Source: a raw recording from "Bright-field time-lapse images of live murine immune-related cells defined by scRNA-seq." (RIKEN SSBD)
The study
The depositors filmed single live mouse cells, isolated each with an automated cell picker and profiled it by single-cell RNA sequencing, which gave its type. One set covers three cell lines (T cell, leukemia, hematopoietic progenitor); the other covers primary blood CD4+ T, CD8+ T and B cells.

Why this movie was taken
It is one of many in a collection pairing label-free movies with sequencing-defined cell types, and was not chosen for any event. This cell was typed as the hematopoietic progenitor line; the three lines were imaged as a mixture (inferred from the file name). Greyscale bright field, Nikon Ti2-E inverted microscope, 20x objective, one focal plane; brightness is optical contrast and depends on focus, not a reporter. 30 frames, 1 min apart, 0 to 29 min; none dropped or averaged. The field is 32 x 32 µm, enlarged 4x (bicubic) to 0.08 µm per pixel, so fine detail is limited; contrast is fixed. The crop appears re-centred on the cell in each frame (inferred), so travel cannot be read. No treatment or stimulus is recorded; medium, temperature and substrate are unknown.

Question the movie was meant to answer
No specific question is stated; what do this cell's outline, size and internal texture do over 29 min, if anything?

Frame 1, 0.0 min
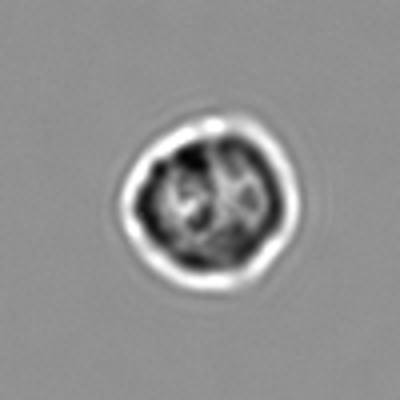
This is a single mouse hematopoietic progenitor, typed afterwards from its RNA. Cells of this kind normally grow in suspension: a large nucleus fills much of the cell, with a thin shell of cytoplasm holding mitochondria, vesicles and ribosomes. Beneath the membrane, an actomyosin cortex pulls the surface toward a sphere, while local cortical weakening or actin assembly can push out blebs, ruffles or a leading protrusion. With no stimulus recorded, the movie samples the cell's baseline behaviour: how steady its cortex, volume and organelle arrangement are over half an hour.

At the start the cell is rounded and intact, about 12 to 14 µm across, and its continuous, sharp refractile border suggests a membrane that still holds a dense cytoplasm. The outline is slightly angular, with flatter stretches and blunt corners, so cortical tension is probably not quite uniform, but no bleb, extended protrusion or division furrow is visible. The interior is heterogeneous: dense patches lie against one side of the cortex, and paler areas surround darker bodies nearer the centre. These could be nuclear lobes or folds, nucleoli, or clustered organelles and vacuoles; without a label, one focal plane cannot separate them. The cell looks viable, probably in interphase, but one frame cannot establish either.

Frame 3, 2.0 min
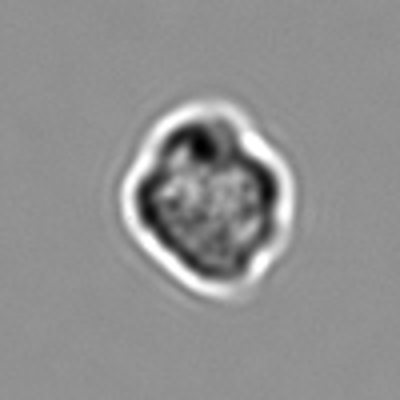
The progenitor's cortex is actively deforming the cell: within two minutes it goes from nearly round to elongated, with a broad, blunt lobe at one end. At 1 min only a shoulder with a shallow notch beside it has formed; by 2 min the lobe is several micrometres wide and indented on both flanks, and a smaller notch has appeared near the opposite end. The long axis grows by about 2 µm while the width narrows slightly, so this looks like redistribution of contents rather than swelling.

Actomyosin contraction around the lobe's base probably pushes cytoplasm into a region of weaker cortex, perhaps with some actin assembly at the tip. A dense body, probably the patch seen earlier beside the cortex, now lies inside the lobe, so this is not an organelle-free bleb. The finer interior grain suggests that organelles have shifted, although cell rotation or focus could contribute. The off-centre indentations do not suggest a division furrow.

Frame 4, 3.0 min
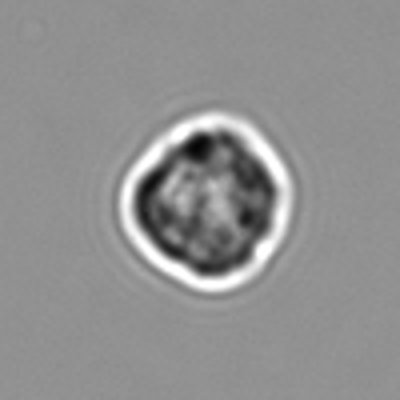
The progenitor is drawing its lobe back in and rounding up, so the elongation was a brief excursion rather than the start of a stable leading end. Within one minute the long axis shortens by roughly 1.5 µm while the width barely changes. The lobe merges into a blunt corner as the notches on its flanks largely smooth out, while the notch near the opposite end persists but is shallower.

In other cells, a bulge like this retracts when actin reassembles beneath its membrane and myosin contracts the new cortex; that probably happens here. Because the outline shrinks without widening, the returned cytoplasm may thicken the cell along the viewing axis; real volume loss is not needed. The dense body stays at the former lobe, now close against the cortex, while the other internal patches rearrange, suggesting that the contents shift as the cortex moves. The cell turning so that its lobe faces along the viewing axis could also contribute.

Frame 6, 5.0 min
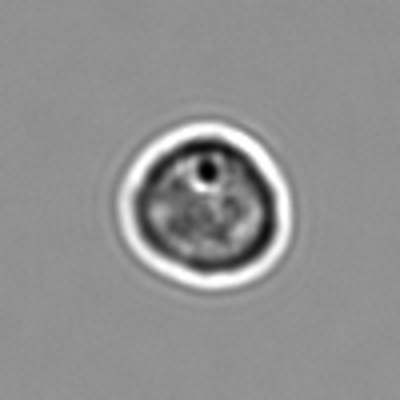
The progenitor finishes taking in its lobe and settles into a compact, nearly round form, as expected when cortical tension evens out after a local push. By 4 min the notch near the end opposite the former lobe, already shallow at 3 min, has gone. By 5 min the cell is about 1 µm shorter along the former lobe's axis than at 3 min and its width is unchanged, leaving only flattened sides and blunt corners.

Inside, the dense patch at the former lobe changes most. It is still a wedge against the cortex at 4 min, but by 5 min a compact body, about 1.5 µm across, sits apart from the cortex with a bright inner rim. If it is the same object, it has moved inward by over a micrometre, perhaps carried by the retracting cortex. Its sharp contrast suggests a vacuole, macropinosome or lipid droplet, but a surface fold or small bleb seen end-on would look similar, so my earlier use of it to argue against an organelle-free bleb was too firm. Rotation or focus could also contribute.

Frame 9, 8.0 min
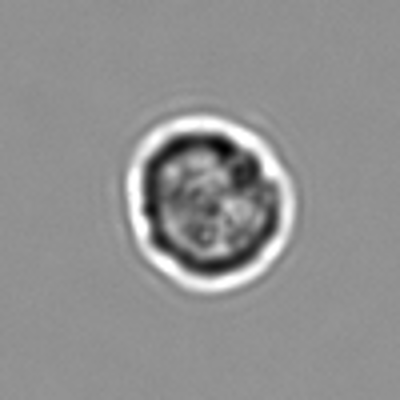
The progenitor stays restless after rounding up: its cortex now makes small, short-lived deformations at changing sites instead of one large lobe. At 6 min a blunt bulge a few micrometres wide appears roughly opposite the dense body; by 7 min it has largely flattened, while shallow notches make the outline polygonal. By 8 min parts of the border are smoother, but indentations remain on two sides. The cell's size barely changes, so contractile patches probably form and relax around the cortex, shifting cytoplasm without clear swelling. The even tension I inferred at 5 min was at best a brief pause.

The dense body, if it is one object, shifts nearly 3 µm sideways between 6 and 7 min. By 8 min a fainter, mottled patch lies against the cortex beside a new notch. A vacuole carried by cytoplasmic flow or cell turning, then leaving focus, could explain this. The adjoining notch makes a surface fold equally plausible; fusion with the membrane cannot be established.

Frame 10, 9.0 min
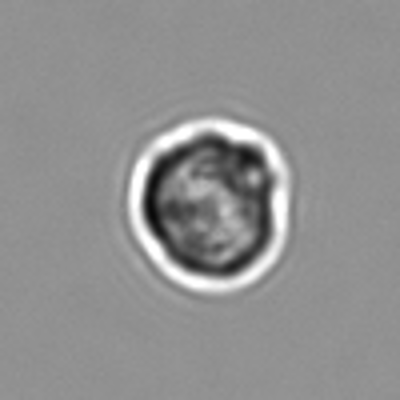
The progenitor's deformation now concentrates at one site: the cortex beside the mottled patch forms a blunt knob about 3 µm wide, while the opposite flank smooths out. At 8 min this sector held the patch and a notch. By 9 min indentations flank the knob, and the adjoining side has flattened to slightly concave. The cell's overall size barely changes, so local contraction beside a more yielding stretch of cortex probably redistributes cytoplasm, as in the first lobe but on a smaller scale.

Inside the knob, a bright spot about 1 µm across sits next to dense material, and a dark band separates it from the paler interior. The spot could be a fluid-filled vacuole or macropinosome, or the earlier body at another focal depth, since focus can invert its contrast. The band equally fits a membrane fold at the knob's base. The patch's persistence beside a moving cortex slightly favours a surface fold or bleb, without excluding a vacuole.

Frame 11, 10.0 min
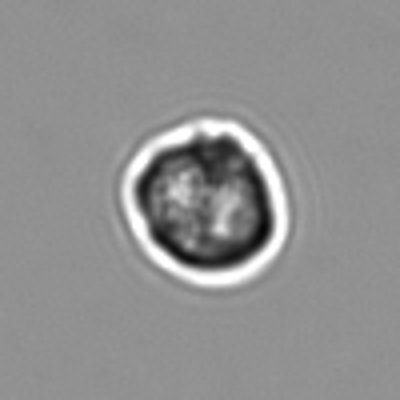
The progenitor partly absorbs its knob within a minute and turns as it does so, so this is another short-lived cortical deformation rather than a growing protrusion. The outline and the internal pattern both match those of 9 min turned by about 25 degrees, which carries the knob around as a smaller, blunt corner still notched on one side; the concave flank on its other side bows outward and smooths. The cell's projected area falls by about 5%, with no gain in width, so it has probably rounded slightly along the viewing axis, or focus has shifted a little; there is no sign of swelling.

The dense patch, its pale spot (now fainter) and the neighbouring notch shift together by roughly 2 µm around the periphery. Because the rest of the interior and the outline follow, turning of the whole cell explains this better than a vacuole drifting alone or cortical flow alone. The patch now reaches inward as a wedge several micrometres long between two paler areas. It could be organelle-rich cytoplasm in a nuclear indentation, or a surface fold crossing the focal plane. With no matching indentation at the opposite pole, a division furrow is not supported.

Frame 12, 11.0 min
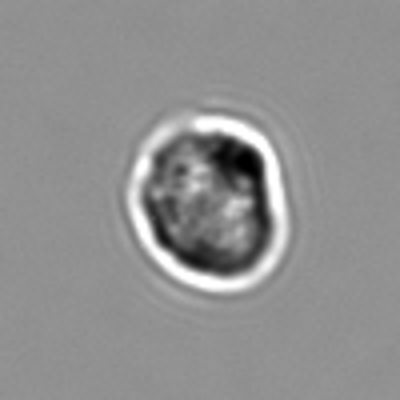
The progenitor turns back and pushes out a new bulge: the outline and interior match those of 10 min turned by about 25 degrees in the sense opposite to the previous turn, so the cell is rocking in place and not rolling steadily one way. It also lengthens by about 1 µm without narrowing, while a previously flat stretch of cortex bows outward into a shallow bulge several micrometres wide. The refractile border fades abruptly along this bulge, and paler grey cytoplasm reaches close to the edge. This stretch is probably thinner, as in a low bleb or early lobe, although its edge could instead lie outside focus. The flank across the cell flattens to slightly concave, so contraction there may help drive the outward push. The projected area rises by about 6%, which slight flattening along the viewing axis or focus could explain without swelling.

The dense patch and its pale spot swing back by about 2 µm around the periphery, following the turn. The patch condenses into a very dark mass against the cortex, and the wedge between the two paler areas largely disappears. That weakens my suggestion of organelles in a nuclear indentation, since turning within the image plane should not hide a stable nuclear fold, though tilting could. Packed organelles or a surface fold remain possible.

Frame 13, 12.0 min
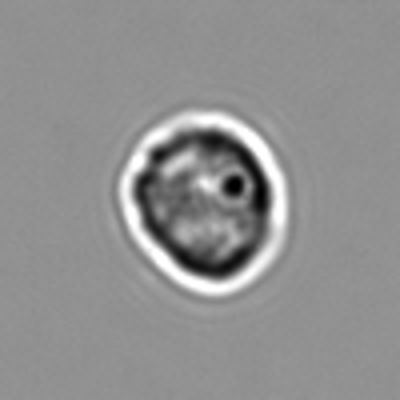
The progenitor relaxes to a smoother oval: the flank that was flat to slightly concave bows outward, and the low bulge regains a strong refractile border, leaving a small notch at its edge. This probably reflects more even cortical tension, with the bulge taken back into the contour. The outline widens by about half a micrometre and keeps its length, but the dark inner margin is also more uniform, so a focus shift could account for this without swelling.

The dense mass against the cortex gives way to a round, very dark body about 1.6 µm across, ringed by a paler halo and separate from the cortex, much like the body at 5 min. It lies within 1 µm of the earlier pale spot, so that spot could be the same object with contrast inverted by focus. Its symmetry favours a vacuole, macropinosome or lipid droplet over the surface fold I leaned toward, though a small bleb seen end-on remains possible.

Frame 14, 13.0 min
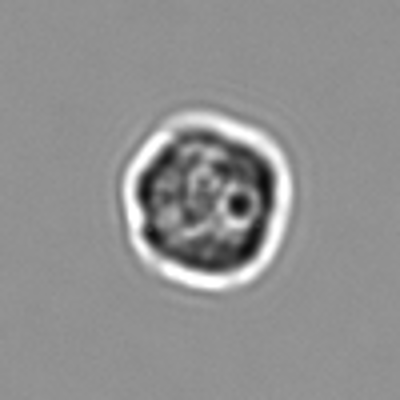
The progenitor's cortex tightens unevenly again, ending the smoother state seen at 12 min. The outline shortens by about half a micrometre and widens by nearly as much, becoming polygonal and less elongated, with a slightly concave stretch near the dark body and flatter flanks elsewhere. The projected area is unchanged, so local contraction probably redistributes cytoplasm within the image plane, without swelling or evident thickening.

The round dark body persists, shifted by about 1.5 µm, at nearly the same size but with a thicker, brighter rim. Keeping its symmetry while the nearby cortex changes shape further favours a vacuole, macropinosome or lipid droplet over a surface fold. The small notch on the opposite flank either moves about 4 µm or is replaced by a new one. A turn within the image plane would carry body and notch in opposite directions, yet both shift the same way, so tumbling or independent cortical remodelling fits better.

The rest of the interior becomes more finely mottled, with small arcs and rings near the centre; rearranged organelles or a different focal depth could produce this.

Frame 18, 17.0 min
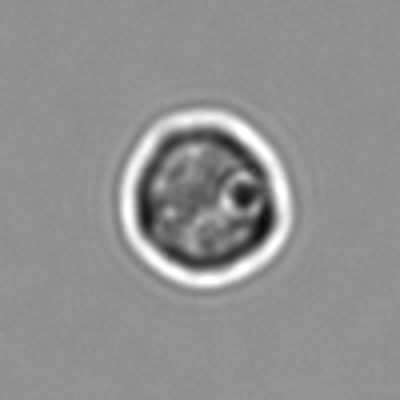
The progenitor goes through its strongest deformation since the first lobe, then rounds up again. By 14 min a broad lobe encloses the dark body, with notches on both flanks, while blunt corners push out on two other sides and the long axis grows by about 1 µm. Cortical contraction at the notches probably squeezes cytoplasm into more yielding stretches. By 15 min the lobe is largely absorbed, with one flank notch still distinct, and by 16 to 17 min the outline is smooth and back to its earlier size. This reversal argues against a division furrow or swelling.

The body becomes oval in the lobe, blurs as the lobe retracts, appears as a dark wedge at the cortex by 16 min, then regains its round, haloed form. Such persistence favours a vacuole or lipid droplet over a bleb seen end-on, and the earlier wedges and dense masses were probably this same object, tilted or out of focus. Lobes recur near it, perhaps marking a persistently weak or polarised cortical region, or simply flow carrying it there.

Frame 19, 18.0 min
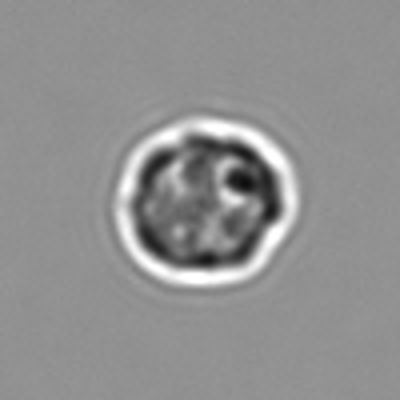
The progenitor tightens its cortex unevenly again and appears to turn its contents, ending the smooth phase within a minute. The outline widens by almost 1 µm and shortens by a similar amount, so cytoplasm is probably redistributed without clear swelling. One flank near the dark body becomes slightly concave, and the dark inner margin develops steps elsewhere, consistent with several local contractions; no matching pair of indentations suggests a furrow.

The dark body shifts about 1 µm, while a pale spot across the cell moves nearly 2 µm in the opposite direction. Both are displaced in the same rotational sense, by roughly 20 to 30 degrees, and a grey patch between them may follow. This supports partial in-plane turning of the cell or its interior, though the new indentations require cortical remodelling too. The body becomes oval and its halo opens toward the cortex, so a vacuole or droplet may be deforming or tilting, or a focus shift may alter its shape.

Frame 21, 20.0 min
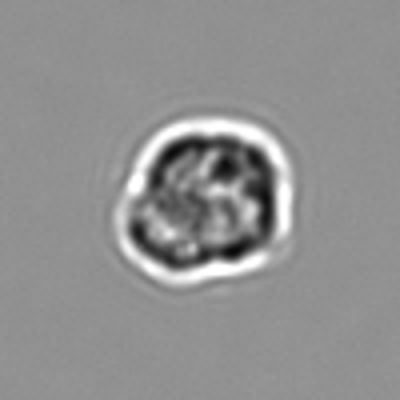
The progenitor moves from scattered cortical tightening to a focused push, forming a broad lobe across the cell from the dark body. At 19 min it is only polygonal, with the concave flank straightened. By 20 min a sharp notch and a shallow concavity bracket the lobe, while overall size barely changes, so contraction at its base probably squeezes cytoplasm into it. These indentations cut off one side rather than the middle, so a furrow remains unlikely. This lobe's position weakens my suggestion of a persistently weak cortical region near the body.

At another corner, the refractile border breaks off and faint grey material extends about 1 µm beyond it, as in a small, thin bleb, though an out-of-focus edge could look similar.

The body barely moves and regains a nearly complete halo by 19 min, then shifts just over 1 µm and becomes irregular as its halo breaks up. The turning suggested at 18 min therefore did not continue steadily; a vacuole or droplet tilting or changing focal depth remains the simplest reading.

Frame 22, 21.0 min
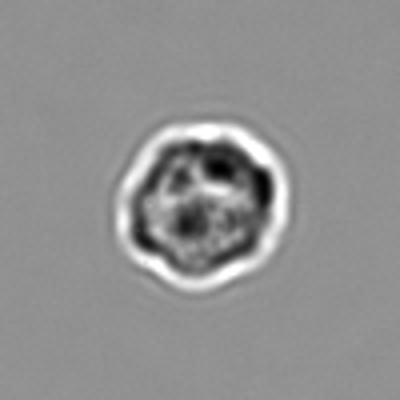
The progenitor breaks up its focused push within a minute: the broad lobe is taken back in, and the cortex returns to scattered tightening. The sharp notch at the lobe's base smooths out, while a new shallow concavity cuts into the lobe's former front, leaving two blunt corners. The older concavity nearby shallows to an almost straight side, and the flank beside the dark body flattens with a step in its inner margin. The cell's projected area falls by only about 4%, so contraction has probably spread to several patches, one of them over the lobe itself. These indentations are scattered around the cell without narrowing its middle, so a furrow remains unlikely.

The corner that resembled a thin bleb regains a continuous refractile border, fitting either bleb retraction or a return to focus.

The dark body moves only about half a micrometre, becoming a compact oval with a bright arc on its inner side. A darker patch about 2 µm across also emerges near the cell's centre, possibly a nucleolus, nuclear fold or organelle cluster brought into focus.

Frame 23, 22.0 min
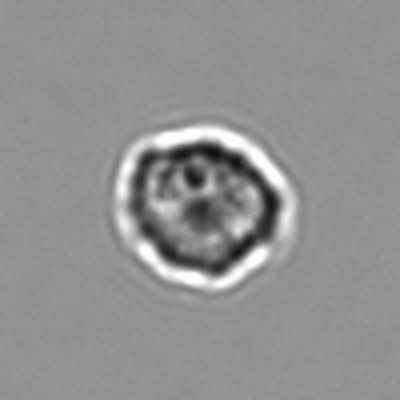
The progenitor pushes out a blunt corner while some of its contents shift around the periphery. The dark body travels about 2 µm, and the grey patch beside it, the central dark patch and a fainter patch across the cell each shift by 1 to 2 µm in the same rotational sense. Partial in-plane turning could produce this, but the support is weaker than at 18 min: the angles differ, from roughly 20 to 40 degrees, no single turn brings the rest of the interior into register with the previous minute, and the outline does not turn with it. Cytoplasmic flow, tilting or rearranged organelles explain it as well.

The outline is also remodelled: the shallow concavities at the former lobe straighten into flat sides, and the cell lengthens by about 0.7 µm with only slight narrowing. Where it lengthens, the refractile border fades and breaks off beside the new corner, fitting a low, thin bleb or an edge out of focus.

The body becomes smaller and rounder, with a nearly closed halo, again favouring a vacuole or droplet. The central patch persists but blurs, so it is probably a real internal structure, perhaps nuclear.

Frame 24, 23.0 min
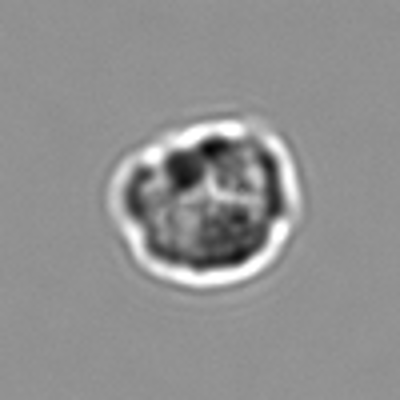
The progenitor's cortex goes through its most uneven state so far: the flank beside the dark body is drawn nearly flat, with an inner margin that steps in by up to about 1 µm, while the opposite side relaxes from a blunt corner into a smooth arc. The longest dimension grows by about half a micrometre with no narrowing, and the projected area rises by about 7%, so the cell probably flattens along the viewing axis, although a focus shift could add to the apparent size. At a new corner near the flattened flank, the refractile border fades, again fitting a thin bleb or an edge out of focus. The outline resembles the previous one turned by roughly 30 degrees, and the body moves in the same sense, so some of this change may be the cell turning; the rest of the interior does not match well enough to confirm it.

Shallow notches now lie on roughly opposite sides of the cell, but with no deep narrowing between them, they more likely mark local contractions than a furrow.

The dark body shifts about 1 µm but broadens to nearly 3 µm and loses its halo, perhaps as a vacuole or droplet tilts, defocuses or overlaps a cortical fold. Branching pale clefts now divide the interior, possibly cytoplasm between nuclear lobes or folds at the cell surface. The central patch can no longer be identified, so calling it a persistent structure was premature.

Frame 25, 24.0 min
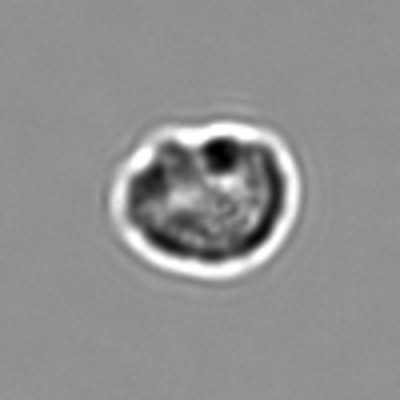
The progenitor concentrates its cortical tightening on the flank beside the dark body while the opposite side stays rounded, leaving the cell more elongated than at any earlier time, at about 1.3 to 1. That flank, nearly straight at 23 min, now dips by about 0.8 µm between two shoulders, and the opposite side forms a smooth arc. The facing notches disappear within the minute, so they were transient dents and not a furrow. The cell narrows by about half a micrometre with no lengthening, so it has probably thickened along the viewing axis, reversing the flattening I suggested. The faded corner regains a continuous border, as after bleb retraction or a return to focus.

A compact, very dark body about 2.5 µm across now abuts the cortex, with a bright patch on its inner side. It could be the broad body moved about 3 µm around the periphery, or the neighbouring dark cap, less than 1 µm away, so my identification at 23 min is uncertain. The pale clefts have gone, favouring transient surface folds or cytoplasmic gaps over fixed nuclear lobes, though tilting could hide them.

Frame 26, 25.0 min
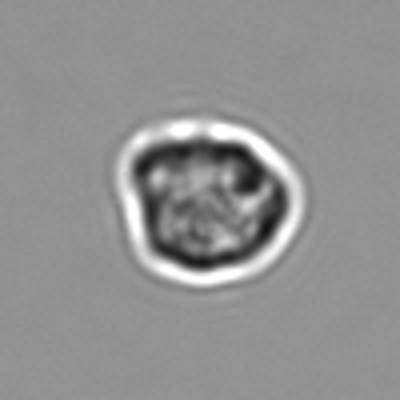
The progenitor's dented flank relaxes, and the whole cell probably turns by about 40 degrees. The dark body travels nearly 3 µm around the periphery, roughly 40 degrees, and the bright patch on its inner side keeps pace. A nearly straight flank now lies beside the body in the same relation as the concavity did at 24 min, so it is probably that same flank carried around and partly filled out, with less need for a new contraction beside the body. The rest of the interior and the outline fit such a turn better than no turn, but only moderately, so local cytoplasmic flow could still contribute. Another side becomes slightly concave, leaving blunt corners between the two flanks.

The short axis grows by about 0.7 µm with almost no change in the long axis, so the cell has probably spread slightly in the image plane, reversing the last narrowing; the more continuous dark inner margin means focus could contribute.

Pale material now separates part of the body from the cortex, fitting a vacuole or droplet better than a fixed surface fold, although its irregular outline joins the dark margin on one side.

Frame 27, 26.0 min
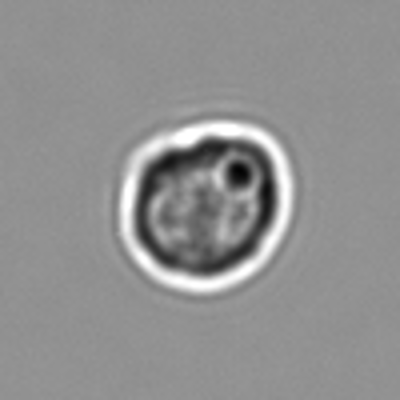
The progenitor rounds up again as the uneven tightening around its cortex relaxes, and its interior turns back part of the way, by about 20 degrees in the sense opposite to the previous minute. Both flanks that were flat or slightly concave bow outward, and the corner beyond the dark body is taken in. The long axis shortens by roughly 0.6 to 0.9 µm while the short axis barely changes, so contents are redistributed, perhaps partly along the viewing axis, without evident swelling. Relaxation is incomplete: a shallow dip on one side has sharpened into a stepped notch, probably a remaining local contraction. It has no partner across the cell, so a furrow remains unlikely.

The dark body shifts about 1 µm and regains a round core, just under 2 µm across, with a complete pale halo. Its join with the dark margin at 25 min was therefore probably overlap or tilt. It also appeared round during the smooth phases at 12 and 17 min, suggesting a durable vacuole or lipid droplet that cortical deformation distorts or moves out of focus. Pale arcs now bound much of the mottled interior, possibly marking the nuclear edge.

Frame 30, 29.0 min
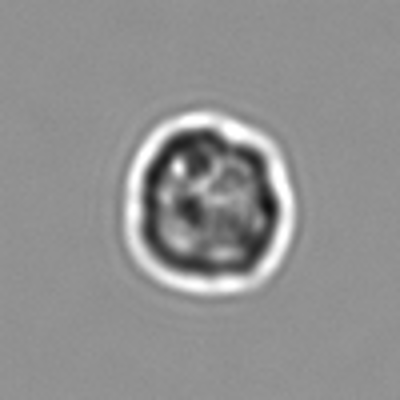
The progenitor completes its relaxation, then tightens its cortex unevenly again. By 27 min the stepped notch is gone and the cell is a smooth oval with one nearly straight flank. By 28 min it is almost round, but by 29 min a sharp notch and several flattened or slightly dented stretches break the contour. Its projected area rises by about 7% in that last minute as it elongates by about 1 µm, which flattening or a focus shift could explain; contractile patches probably keep forming and relaxing without clear swelling. The notch has no matching partner, so a furrow remains unsupported.

The dark body stays round and haloed at 27 min but becomes irregular at 28 min, although the outline is smooth. Cortical distortion alone therefore does not explain its changing shape, as I suggested at 26 min; tilt or focal depth must probably contribute. At 29 min a paler, partly ringed body, a central dark patch and a cortical wedge all lie 3 to 4 µm away. A turn of 60 to 70 degrees would bring the interior roughly into register and put the dark body within 1 µm of the ringed one, so that is the likeliest match, though not a secure one.

Across 29 min, the cell stays intact and restless, with no sustained leading end or division.

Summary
This hematopoietic progenitor behaves as a rounded cell whose cortex never settles: local tightening dents some stretches while others bulge, and each shape is reversed within a few minutes. Actomyosin contraction, with cytoplasm pushed toward yielding cortex, probably drives this, though no molecule was labelled. From 0 to 2 min the cell elongates and forms a broad lobe, then draws it in by 5 min. Smaller bulges and notches follow at 6 to 8 min, and a knob forms at 9 min and shrinks at 10 min as the cell turns about 25 degrees, then turns back at 11 min. The cell smooths at 12 min, makes another large lobe at 14 min and is smooth again by 16 to 17 min. A third lobe at 20 min breaks up by 21 min, and the strongest remodelling follows: at 23 to 24 min one flank is drawn in by up to about 1 µm and the cell reaches its greatest elongation, 1.3 to 1. It rounds up at 26 to 28 min, and a new notch appears at 29 min. Inside, a dark, often haloed body repeatedly shifts and changes appearance. The cell stays intact, without dividing or forming a lasting leading end.

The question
The movie answers partly. The outline is answered clearly: it alternates between smooth and lobed or polygonal, with lobes at 2, 14 and 20 min, a knob at 9 min, a deeply drawn-in flank at 23 to 24 min, smooth phases at 5, 12, 16 to 17 and 27 to 28 min, and a notch at 29 min. Size is answered partly: projected dimensions fluctuate by about 1 to 2 µm, and projected area varies with a coefficient of about 4%. The area averages about 4% more from 12 min onward, but one focal plane cannot separate slight flattening or focus from volume. Texture clearly rearranges from minute to minute, and a round, haloed body stands out at 12 to 13, 17 and 26 to 27 min, but tilt and focus prevent its identification. Migration cannot be judged because the crop appears re-centred.

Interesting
1. Lobes and notches reverse within one to a few minutes, at changing sites. Two other cells of this line in the same collection also bulge and round up again, one mildly and one with much larger protrusions, so restlessness is not peculiar to this cell. In other cells, blebs expand in about 10 to 30 s and are drawn back over 1 to 2 min as a new cortex contracts (PMC4632591), so one frame per minute would miss their growth. The behaviour could reflect an excitable actomyosin cortex or failed attempts to polarise. I am confident of the reversals, not the mechanism. Test: image F-actin and myosin II every few seconds, with and without blebbistatin or a ROCK inhibitor, and compare the three lines.

2. The haloed body recurs at about 1.6 to 2 µm across, suggesting a durable vacuole, macropinosome or lipid droplet. Dark with a bright ring is also how the dense cell itself looks against its medium, a weak hint at a dense droplet or lysosome over a watery vacuole; it is weak because contrast can invert with focus, as a round inclusion in a T-line cell of this collection appears to do. I am moderately sure it is internal, but less sure it is one object throughout, since its identity is uncertain at 23 to 24 and 29 min. Test: z-stacks with a neutral-lipid dye, fluid-phase dextran and a lysosomal marker.

3. The cell rocks in place. The interior, even leaving out the dark body, turns as a unit by about 25 degrees at 10 min and back at 11 min, with the outline following; it turns by about 30 degrees at 18 min and about 20 degrees at 26 min, and probably by larger angles at 25 and 29 min. The sense reverses repeatedly, so there is no steady rolling. I am fairly confident of the turns at 10, 11 and 18 min, and less so of the others; at 22 min features shift together but no single turn fits. A loosely attached cell pushed by its own lobes, or nudged by fluid, could do this. Test: fast three-dimensional imaging with nuclear and membrane labels, plus fixed beads on the surface.

